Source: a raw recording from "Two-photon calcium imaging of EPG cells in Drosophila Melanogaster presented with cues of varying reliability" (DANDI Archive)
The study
The authors image EPG neurons, the head-direction (compass) cells of the Drosophila central complex, in head-fixed flies walking on an air-supported ball with a visual stripe and/or wind as direction cues. They ask how cue reliability shapes the head-direction signal and how cues are combined and learned.

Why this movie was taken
It is one of many recordings, not chosen for what it shows. Adult female fly 30 (60D05/GCaMP7f) sees a bright stripe rotating in open loop, independent of its turns; stripe speed, direction and position are not in the file. Two-photon imaging of EPG neurons in the protocerebral bridge, which runs across the frame; each half maps the full circle of directions. GCaMP7f brightens with calcium. Top: fluorescence, mean of 12 planes. Bottom: rise above each pixel's 20th percentile in this clip, more smoothed; leftover brain movement also shows there. 138 frames, 0 to 29.88 s, about 0.22 s apart, two volumes averaged per frame; fixed contrast, in-plane motion correction, no stated bleaching correction. Depth is lost; scale not recorded; the picture may be mirrored. Ball heading (cumulative degrees): 0 at 0 s, -392 at 8 s, -164 at 14 s, -533 at 24 s, -422 at 27 s.

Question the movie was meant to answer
How does EPG activity across the bridge behave over time while a stripe rotates independently of the fly's turns?

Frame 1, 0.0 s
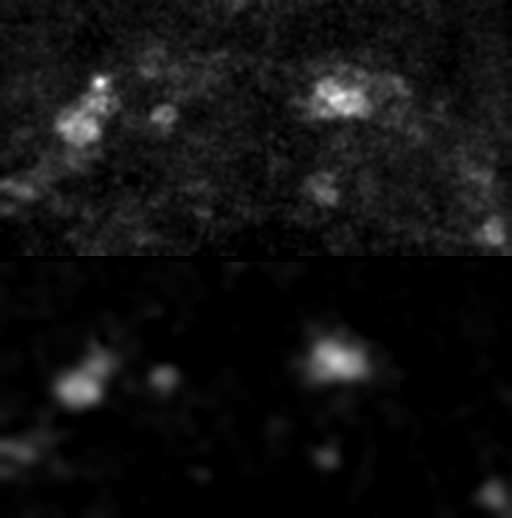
The EPG neurons are the fly's compass cells. Each has dendrites in one wedge of the ellipsoid body ring and sends an axon to one glomerulus of the protocerebral bridge, so the ring's single activity bump appears once in each half of the bridge. In other work, local excitation and broad inhibition keep one bump alive. Turning signals push it around the ring, while visual ring neurons, through plastic inhibitory synapses, tie it to landmarks. Here the stripe rotates regardless of the fly's turns, so visual and self-motion inputs can disagree. The bump might follow the stripe, follow the turns, compromise or weaken.

At the start, the network holds a localized direction signal. GCaMP7f reports high calcium in one group of glomeruli toward the outer part of one half and another near the midline in the other half, with much of the bridge between them dim. This fits two copies of one bump, because the halves repeat the map in the same order across the bridge rather than as mirror images. Both groups also stand above their own low baseline, so the calcium there is probably not constant. The small spots off the main arc may be neurites or cell bodies; I cannot assign them to glomeruli. One frame cannot show which cue sets the bump.

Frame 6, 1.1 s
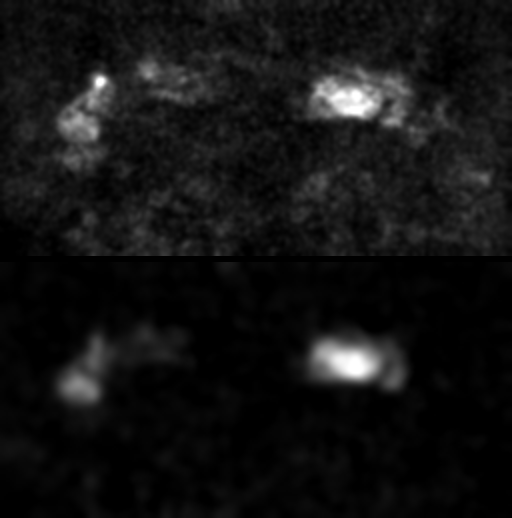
The compass bump is starting to move, with both copies shifting the same way across the bridge. In the half where it sits near the midline, calcium rises over about 0.7 s, then spreads into the neighbouring, more lateral glomeruli. In the other half, the outer group dims slightly while faint calcium appears toward the midline. A matched shift like this is what one moving ring bump would produce, and it supports the two-copies reading. The old positions are still active, so the bump has so far broadened and tilted rather than jumped. GCaMP7f's decay probably adds some of that lag.

Underneath, turning input or the stripe's visual input could be exciting the next ring wedge while inhibition quiets the trailing one; without the stripe's path, I cannot choose. The unequal brightness of the halves is unexplained.

The off-arc spots vanished together within 0.2 s, so they were probably out-of-plane structures exposed by brain movement, not changing calcium.

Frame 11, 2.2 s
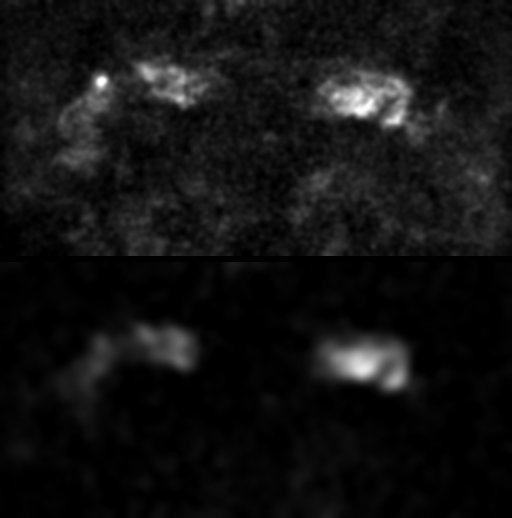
The compass bump keeps moving in the direction it began, and EPG activity now passes from trailing to leading glomeruli in both halves. In the half where it started at the outer end, the outer group fades steadily while the glomeruli toward the midline brighten, overtaking it by about 2.0 s. In the other half, the peak near the midline dims and the lateral neighbours gain calcium. Because old and new glomeruli overlap throughout, this is a graded drift rather than a jump.

The old group takes about a second to fade. GCaMP7f decay probably contributes, but such a gradual decline suggests the trailing neurons lose drive progressively as broad inhibition outweighs their excitation. The handover looks larger in the first half, but without glomerular borders I cannot tell whether the copies truly moved by different angles.

One spot on the outer arm stays bright while its neighbours fade, so it is mostly high baseline fluorescence. Turning and the stripe both remain possible drivers.

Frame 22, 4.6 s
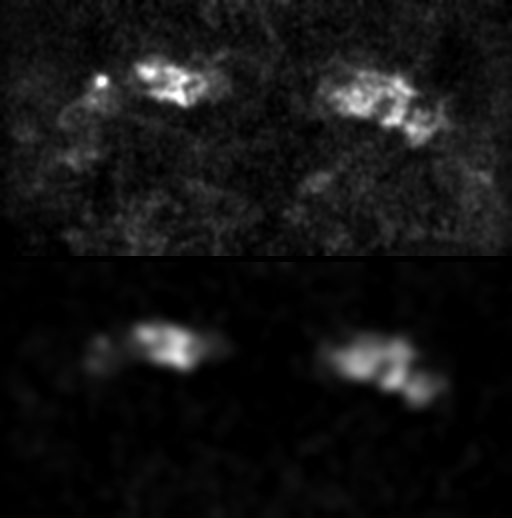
The compass bump stalls, then resumes in its original direction. From 2.2 to about 3.5 s, both copies largely hold their places, so the network sustains a direction signal without steady drift, as expected when local excitation balances broad inhibition and net turning or visual drive is weak or conflicting. From 3.7 s, the trailing outer group fades further while the group nearer the midline in that half strengthens. In the other half, the peak near the midline weakens, and by 4.6 s the next lateral glomerulus has lit up, mostly within the last half second. A faint medial extension appears simultaneously in the first half, again fitting one moving ring bump.

The halves now look similarly bright, so their earlier inequality was not a fixed difference in GCaMP7f expression between the halves; it varies with time or bump position.

The stall is not explained by a lack of turning. Between 2 and 4 s the ball turns about 164 degrees in one direction, among its fastest turning so far, while the bump hardly moves. Turning input is therefore either opposed or given little weight here, and the stripe could be what holds the bump.

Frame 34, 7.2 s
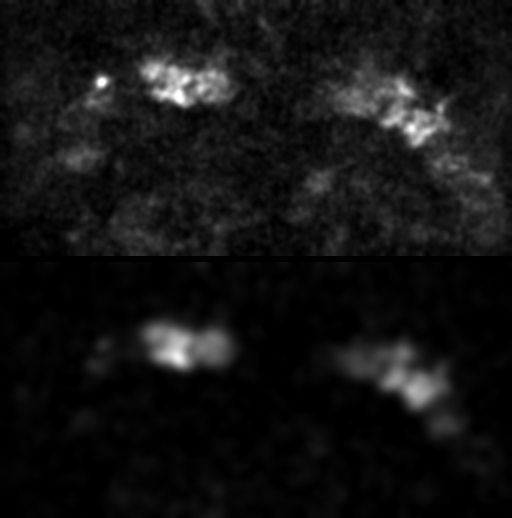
The compass bump takes another small step in the same direction, then nearly stops. From 4.6 to about 5.9 s, the next glomerulus toward the midline fills with calcium in the first half, while in the other half the group near the midline fades and the lateral one becomes the peak. After that both patterns largely hold, with only a weak lateral extension in the second half. The main group in the first half never dims, so its copy widens, probably spanning neighbouring ring wedges that share excitation.

This pause again suggests that the network's excitation and inhibition are holding a heading with little net drive to move it. Since the start, the bump has crossed roughly a third of one map, whereas the ball had turned 365 degrees by 7 s. The EPG signal is therefore not following turns one-for-one. The stripe may be restraining it, or turning input may have low gain; the stripe's path would be needed to decide.

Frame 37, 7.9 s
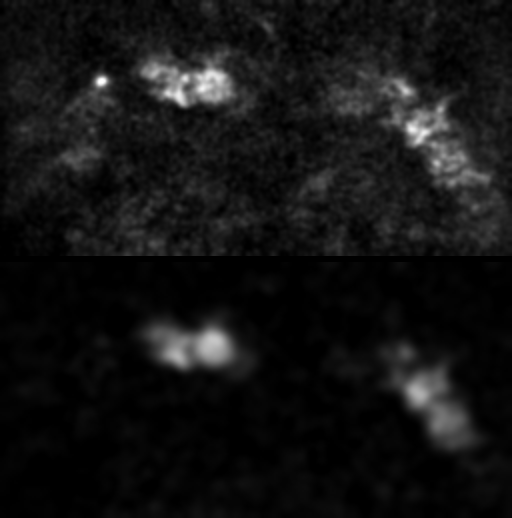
The compass bump starts moving again, in the same direction and more briskly than in the preceding pause. Most of the handover falls between 7.4 and 7.9 s. In the first half, the group nearer the midline overtakes its trailing lateral neighbour, which finally dims. In the other half, calcium near the midline falls almost to baseline while the next lateral glomerulus brightens. The matched shifts fit one ring bump being pushed onward.

The medial group fades in about half a second, faster than the roughly one-second fade at the start. GCaMP7f decay alone therefore probably did not set that earlier pace; gradual loss of drive is likely to have contributed.

This brisk step does not come with fast turning: the ball turns only 27 degrees between 7 and 8 s, slower than during the stall at 2 to 4 s. By now the bump has advanced only a few glomeruli, about half a circle, against about 392 degrees of ball turning. One-for-one tracking of turns looks unlikely here, and a visual shift is the better candidate for the push, but stripe control remains untested.

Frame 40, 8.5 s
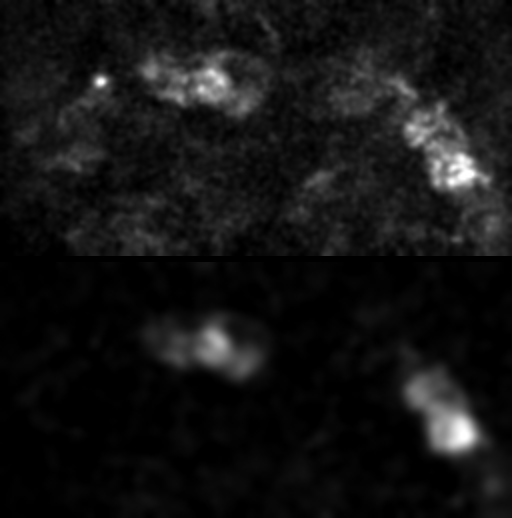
The compass bump keeps moving in the same direction, by roughly another glomerulus. In the first half, the trailing lateral group fades, the middle group remains the peak, and calcium rises in the next glomerulus toward the midline. In the other half, the lateral group catches its medial neighbour by about 8.1 s, then becomes clearly brighter, and a faint glow appears still farther out. Excitation is probably building in the leading ring wedge while inhibition quiets the trailing one.

The copies now differ in shape: one concentrates in a single lateral group, while the other is dimmer and spread over three. In other work, ring wedges projecting to the two halves alternate (PMC9477501), so the bump may be centred on one half's wedge but between the other's. Asymmetric input to the halves, or glomeruli that differ in labelling, are alternatives.

If the drift continues, the lateral copy should reach the bridge's end and reappear near the midline in that half. The ball has reversed since 8 s and turns back 54 degrees in the next second; the bump has not reversed.

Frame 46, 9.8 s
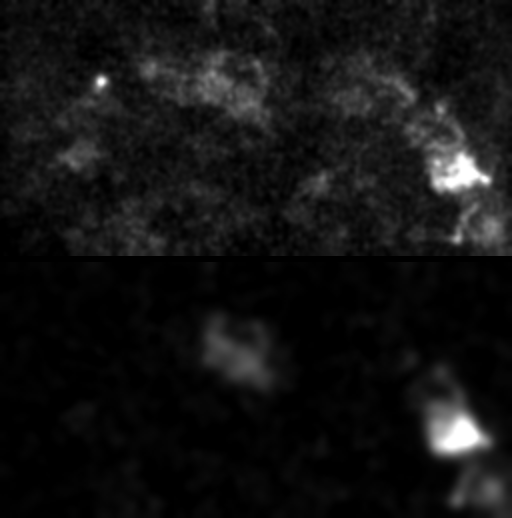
The compass bump creeps on in the same direction while its copies become very unequal. In the second half, calcium keeps rising in the already dominant lateral glomerulus and its medial neighbour fades. In the first half, the trailing lateral group falls to near baseline and the middle peak dims, leaving a weak patch shifted toward the midline.

The network has not lost its bump, and the weak copy need not mean weak drive. The first half's patch has entered medial glomeruli whose resting fluorescence barely exceeds the surrounding tissue, less than half that of most other glomeruli. Fewer or less labelled EPG processes, or greater depth, would make any bump look dim there. Alternating wedges or turn-related asymmetry could add to the inequality.

A rounded body beyond the outermost group, and the thin process beside it, brighten in step with that group rather than after it. They are therefore more likely the cell body and neurite of the same EPG neurons, or their neighbours, than a newly recruited glomerulus. The predicted reappearance near the midline has not happened yet, and the ball has been turning back since 8 s without carrying the bump back.

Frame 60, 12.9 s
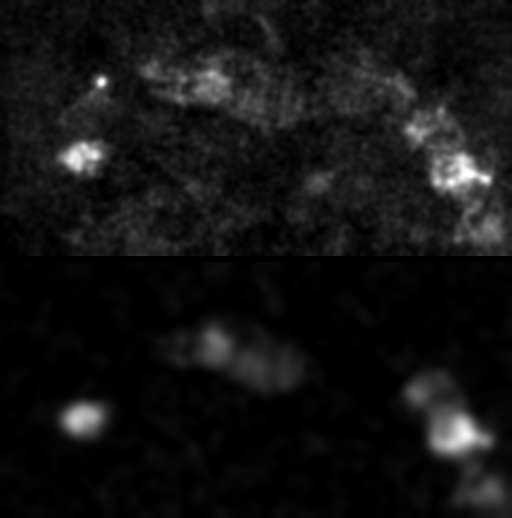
The compass bump stops advancing as one unit and spreads both ways around the ring, then begins to fall back. At about 11.1 s, calcium jumps at the far outer end of the first half, holds until 12.0 s and then climbs again, while that half's main patch extends faintly toward the midline. Because each half maps the full circle, medial and outer-end glomeruli represent neighbouring directions, so this is probably the leading edge wrapping around. The matching glomeruli near the midline in the second half show only a slight rise, but those lie in the stretch with little resting fluorescence, so a weak copy would be hard to see.

Trailing glomeruli flicker on in both halves at 11.3 s, then reactivate together from 12.0 s, growing until 12.6 to 12.9 s while the dominant lateral group dims. This matched backward shift suggests drive opposing the earlier drift, while excitation at the leading side persists. Self-motion fits its timing poorly: the ball has been turning back since 8 s, fastest before 11 s while the bump was still moving forward, so the fall-back lags that reversal by about 4 s. The stripe's motion, or a stretch where its drive is weak, could also do it.

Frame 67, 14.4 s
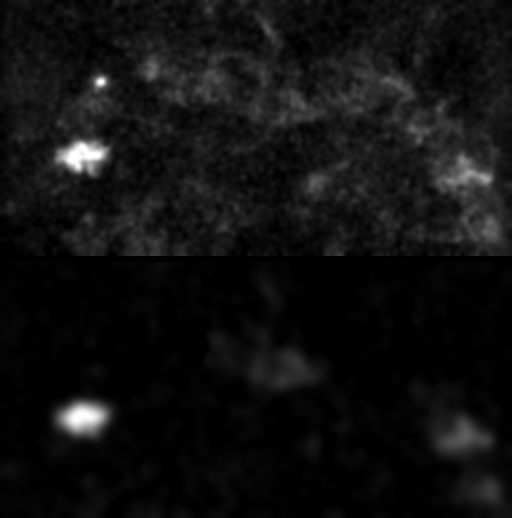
The compass bump resumes its forward course, so the fall-back of the last note was brief. The trailing glomeruli that had reactivated fade again in both halves from about 13.1 s. In the second half the dominant lateral group then dims, most clearly by 14.0 and 14.4 s. The weak central patch shifts toward the midline, while the first half's outer-end group brightens after about 13.3 s to become the strongest signal. Inhibition probably quiets the trailing wedges as excitation gathers at the leading edge.

The opposite trends strengthen the wrap-around reading, because the outer end gains as the old positions lose. By 14.4 s the central patch reaches the glomeruli at the midline, whose calcium has roughly doubled along with the outer end's. This is probably the start of the expected second-half copy, dim because these glomeruli have little resting fluorescence, although the border between the halves cannot be seen. A separate input is therefore less likely.

The ball turned back about 228 degrees between 8 and 14 s, yet the bump finished roughly a quarter circle farther along its original direction. That weakens self-motion as its main driver and makes the stripe more plausible, though the stripe's path is unknown.

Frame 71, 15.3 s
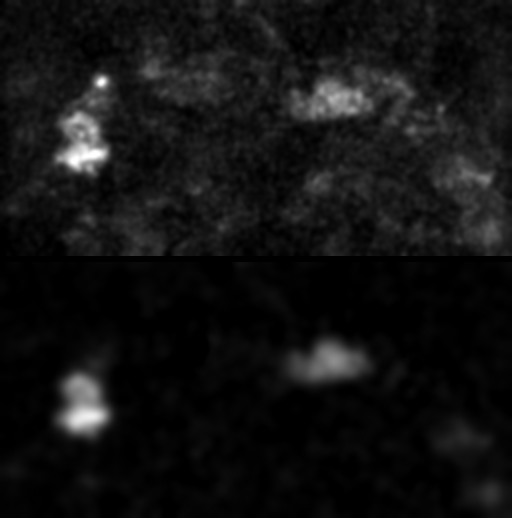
The compass bump completes its wrap around the bridge, and the predicted copy near the midline of the second half now becomes strong. Until 14.8 s the active groups weaken, leaving the visible signal near its lowest; at 14.8 s trailing glomeruli flicker on in both halves for a single frame. By 15.0 s, EPG calcium rises near the midline and in the glomerulus just medial to the first half's bright outer end; both strengthen by 15.3 s, while the second half's lateral group fades sharply. Because each half maps the full circle, this apparent leap is probably only a short step around the ring, as excitation reaches the next wedges and inhibition silences the trailing ones. The dip in signal may mostly reflect the copies crossing dim medial glomeruli.

The paired onset makes a separate input at the outer end unlikely. Without a visible midline border, the central patch may still include some first-half EPG activity.

The bump is now close to its starting position, so it has made nearly one circuit in 15 s. The ball's net heading was only about -180 degrees at 15 s, after reversing from -392 and then turning again, which favours the stripe, untested without its path.

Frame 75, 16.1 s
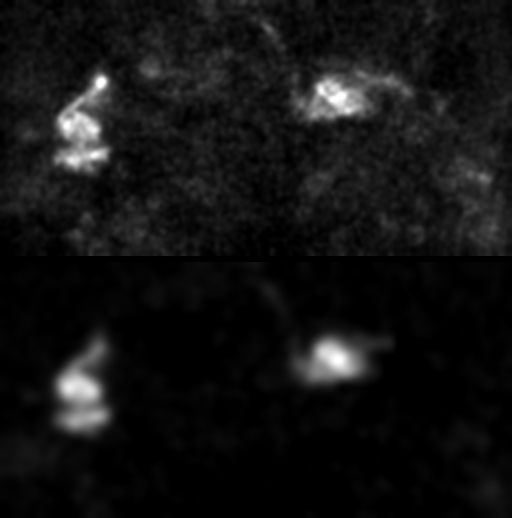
The compass bump takes one more step in its original direction, then settles as two strong, compact copies. Between 15.3 and 15.7 s, the medial neighbour of the first half's outer-end group nearly doubles in brightness and overtakes it; the outer-end group itself dims mainly after 15.7 s. Over the same 0.4 s, calcium near the midline of the second half concentrates into a bright peak, leaving a dimmer medial shoulder, and the last traces at that half's lateral end fade. One ring bump probably consolidated on the new wedges as broad inhibition silenced the old ones. The leading copies then hold while the outer-end group keeps losing calcium.

Thin processes joined to each active group also brighten, one leading to the persistently bright spot on the first half's outer arm. These are probably axons of the active EPG neurons carrying calcium, so that spot may be part of an axon bundle rather than a glomerulus.

The arrangement now broadly resembles the start, consistent with about one circuit of the ring in 16 s. Without the stripe's path, its control remains untested.

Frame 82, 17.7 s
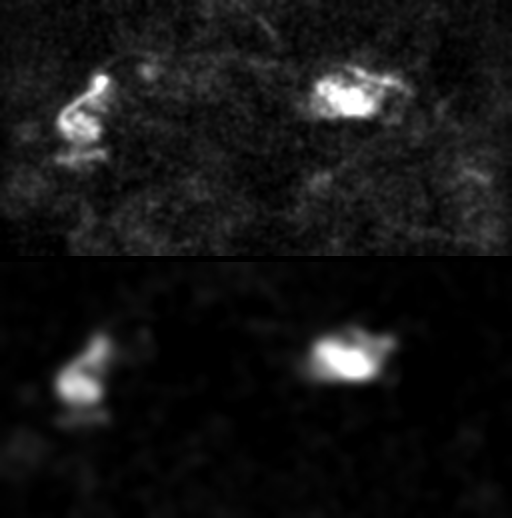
The compass bump creeps into a second circuit in its original direction. In the second half, EPG calcium spreads laterally from the start of this interval: the lateral side of the group roughly doubles between 16.1 and 16.8 s and matches the original peak by 17.4 s, while the medial shoulder fades. In the first half, the trailing outer-end group drops to a faint band, leaving its medial neighbour as the peak, although that neighbour does not brighten. Excitation is probably moving onto the next ring wedges as inhibition silences the trailing ones.

The second-half copy is now clearly stronger, so the bump has not weakened overall. Again one copy gains as the other shrinks, as wedge alternation would predict, though turn-related asymmetry remains possible.

The lateral process beside the second-half copy brightens with it, supporting the neurite reading, while the thin process above the midline fades along with the medial shoulder.

The ball turns in the same net sense as before 8 s, but unevenly: about 19 degrees between 16 and 17 s and about 71 in the next second. The bump's slow creep continues through both, so self-motion and the stripe could both contribute without a matching change of pace.

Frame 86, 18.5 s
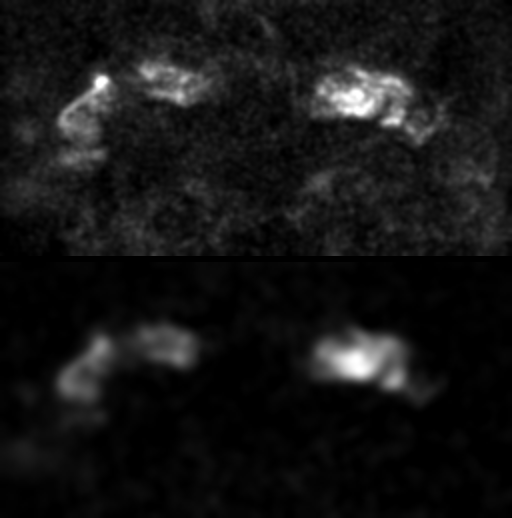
The compass bump takes a quick forward step, extending its second circuit. Until 18.1 s the leading edges barely change while the first half's lateral group fades gradually. Then, mostly between 18.3 and 18.5 s, EPG calcium fills the next glomerular region toward the midline in that half, just as the second half's copy spreads laterally into at least one dimmer neighbour and its original peak weakens. This shared onset fits one ring bump reaching new wedges in both maps.

The trailing group began fading before its replacement lit up, which suggests inhibition or lost drive started the handover, with excitation recruiting the next wedges abruptly. Old and new groups still overlap, so the bump is briefly broad, partly through GCaMP7f decay.

The first half's recovery shows that the shrinking in the last note was a passing stage of the step, consistent with alternating wedges. A turn or a stripe shift could have triggered it; neither is timed finely enough to tell.

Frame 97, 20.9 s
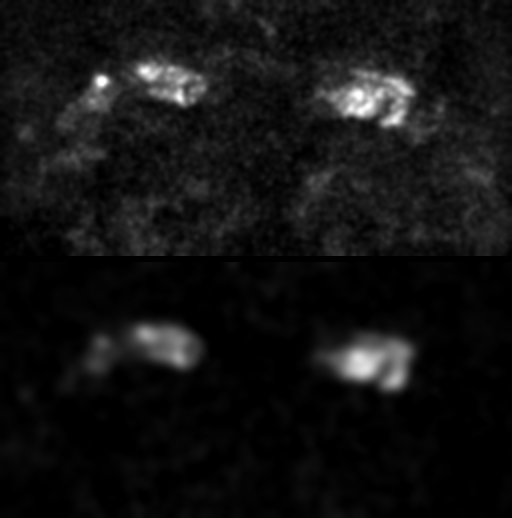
The compass bump stops advancing and sharpens, losing activity at its edges while its core holds. In the first half, the trailing lateral group fades over about 1.5 s to a faint remnant, leaving the recently recruited glomeruli toward the midline as the peak, slightly brighter than before. In the second half, EPG calcium withdraws from the medial edge by about 19.6 s and the original peak dims a little, while the newer lateral part holds. From 20.1 s little changes.

The faint outermost extension in the second half at 18.5 s is mostly gone by 19.0 s, so it did not become the next step. With both flanks trimmed, broad inhibition probably suppressed the weaker wedges while local excitation sustained the winners; GCaMP7f decay would slow the visible fade.

The process below the persistently bright spot dims with the trailing group, supporting the axon reading. Little turning cannot explain the hold, because the ball turns roughly 115 degrees over this interval in its earlier direction. As in the stall at 2.2 to 3.5 s, the bump stays put while the fly turns, so a slow stripe or opposing cues are better explanations.

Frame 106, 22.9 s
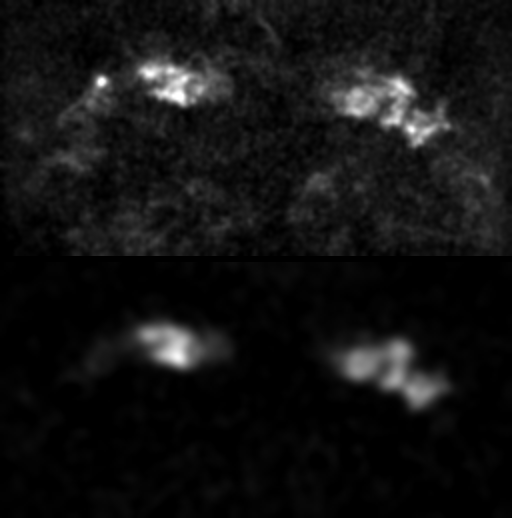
The compass bump leaves its hold and moves forward again in two small steps shared by both copies. At about 21.2 to 21.4 s, EPG calcium in the medial part of the first half's active group rises by about half, just as faint calcium appears in the next lateral glomerulus of the second half. That glomerulus keeps brightening until about 22.7 s, while the original medial peak dims. In the first half, the trailing lateral group fades to almost nothing, and a weak extension toward the midline becomes clear at 22.7 s, together with the last rise in the second half. The shared timing is what one ring bump would produce; the copies engage different glomeruli by different amounts, as alternating ring wedges or unequal labelling would allow.

The newly active glomerulus is probably the one that flickered on at 18.5 s; this time its activity lasts, so its excitation probably now outweighs broad inhibition.

About 7 s after returning near its start, the bump has advanced roughly as far as in the first 7 s. This similar average pace would suit a steadily rotating stripe, but turning has the same net sign in both periods.

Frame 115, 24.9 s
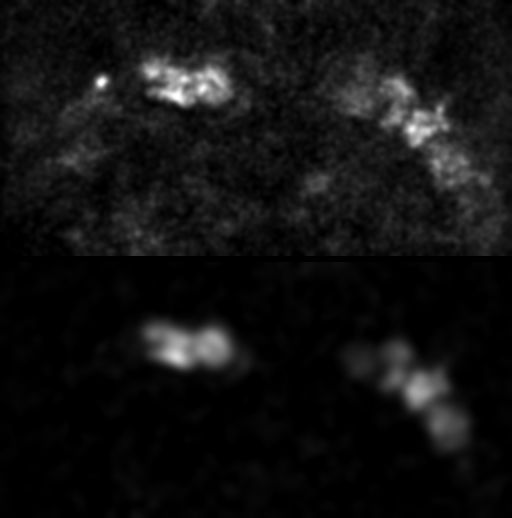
The compass bump holds for about 1.5 s, then steps forward in both halves at once. Until 24.4 s, the leading glomeruli recruited in the last note stay partly active, while the second half's medial group dims only slowly. By 24.9 s, EPG calcium has risen strongly in the first half's glomerulus toward the midline, and the next lateral glomerulus in the second half has lit up from near baseline. Over the same half second, that half's trailing medial group falls to a faint remnant.

This pattern suggests a bump that resists weak drive until the leading wedge's excitation tips the balance, after which broad inhibition quickly silences the trailing wedge. A sudden stripe movement could also cause it. The shared timing again ties both copies to one ring bump.

A turn is a poor explanation. The ball is almost still, turning 14 degrees onward between 23 and 24 s and 11 degrees back in the next second, so this forward step came with little net turning, although a brief movement within a second would not show.

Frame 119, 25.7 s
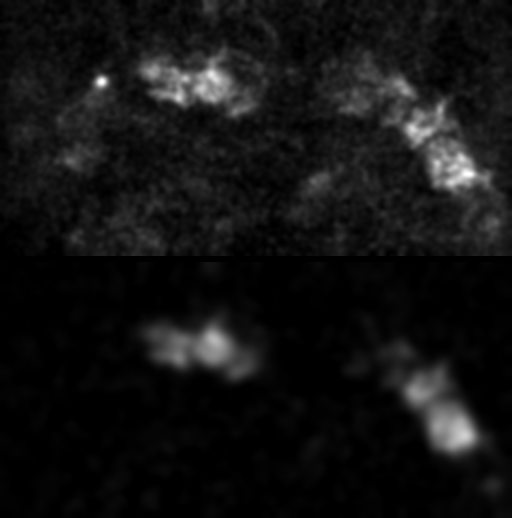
The compass bump keeps moving forward in its second circuit, with the main handover between 25.3 and 25.7 s. In the second half, EPG calcium in the newly lit lateral glomerulus barely changes until 25.3 s, then climbs quickly and overtakes its medial neighbour, while the trailing medial groups sink toward baseline. In the first half, the trailing lateral group dims, its medial neighbour becomes the peak, and a weak extension toward the midline is established by 25.5 s. The shared timing again fits one ring bump: excitation probably builds in the leading wedges as inhibition and lost drive quiet the trailing ones.

The same second-half lateral group reached half its maximum at 8.3 s and does so again at 25.7 s, so the pattern recurs after about 17 s. That regularity would suit a steadily rotating stripe. The ball reversed shortly before both passages, at 8 and 24 s, so the repeat alone cannot exclude self-motion. But the bump steps forward here while the ball turns back by about 55 degrees between 25 and 26 s, and neither reversal carried it backward.

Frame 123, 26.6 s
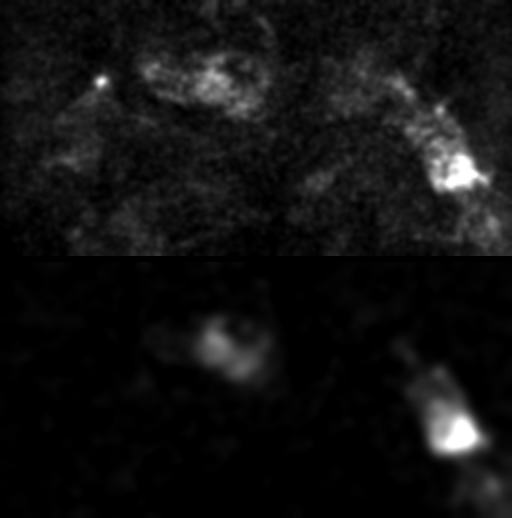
The compass bump creeps forward while its activity concentrates in one copy. In the second half, EPG calcium climbs quickly in the lateral glomerular group until about 26.2 s, most strongly on its outer side, then rises more slowly. Its medial neighbour fades later, clearly by 26.6 s, as the faint body farther out, probably an EPG cell body, brightens with the lateral group. In the first half, the trailing lateral group sinks to near baseline and the peak dims, leaving weaker activity shifted toward the midline. Local excitation is probably boosting the leading wedge as inhibition and lost drive quiet the trailing ones.

The copies became unequal in the same way near 9.8 s, so the imbalance recurs when the bump reaches this position. That favours a fixed cause, most simply the low resting fluorescence of the first half's medial glomeruli, with wedge alternation possibly adding to it. The ball turned back during both passages, so turn-related asymmetry remains possible.

On the first circuit, the first half's outer end lit up about a second after this stage; it is still dim here.

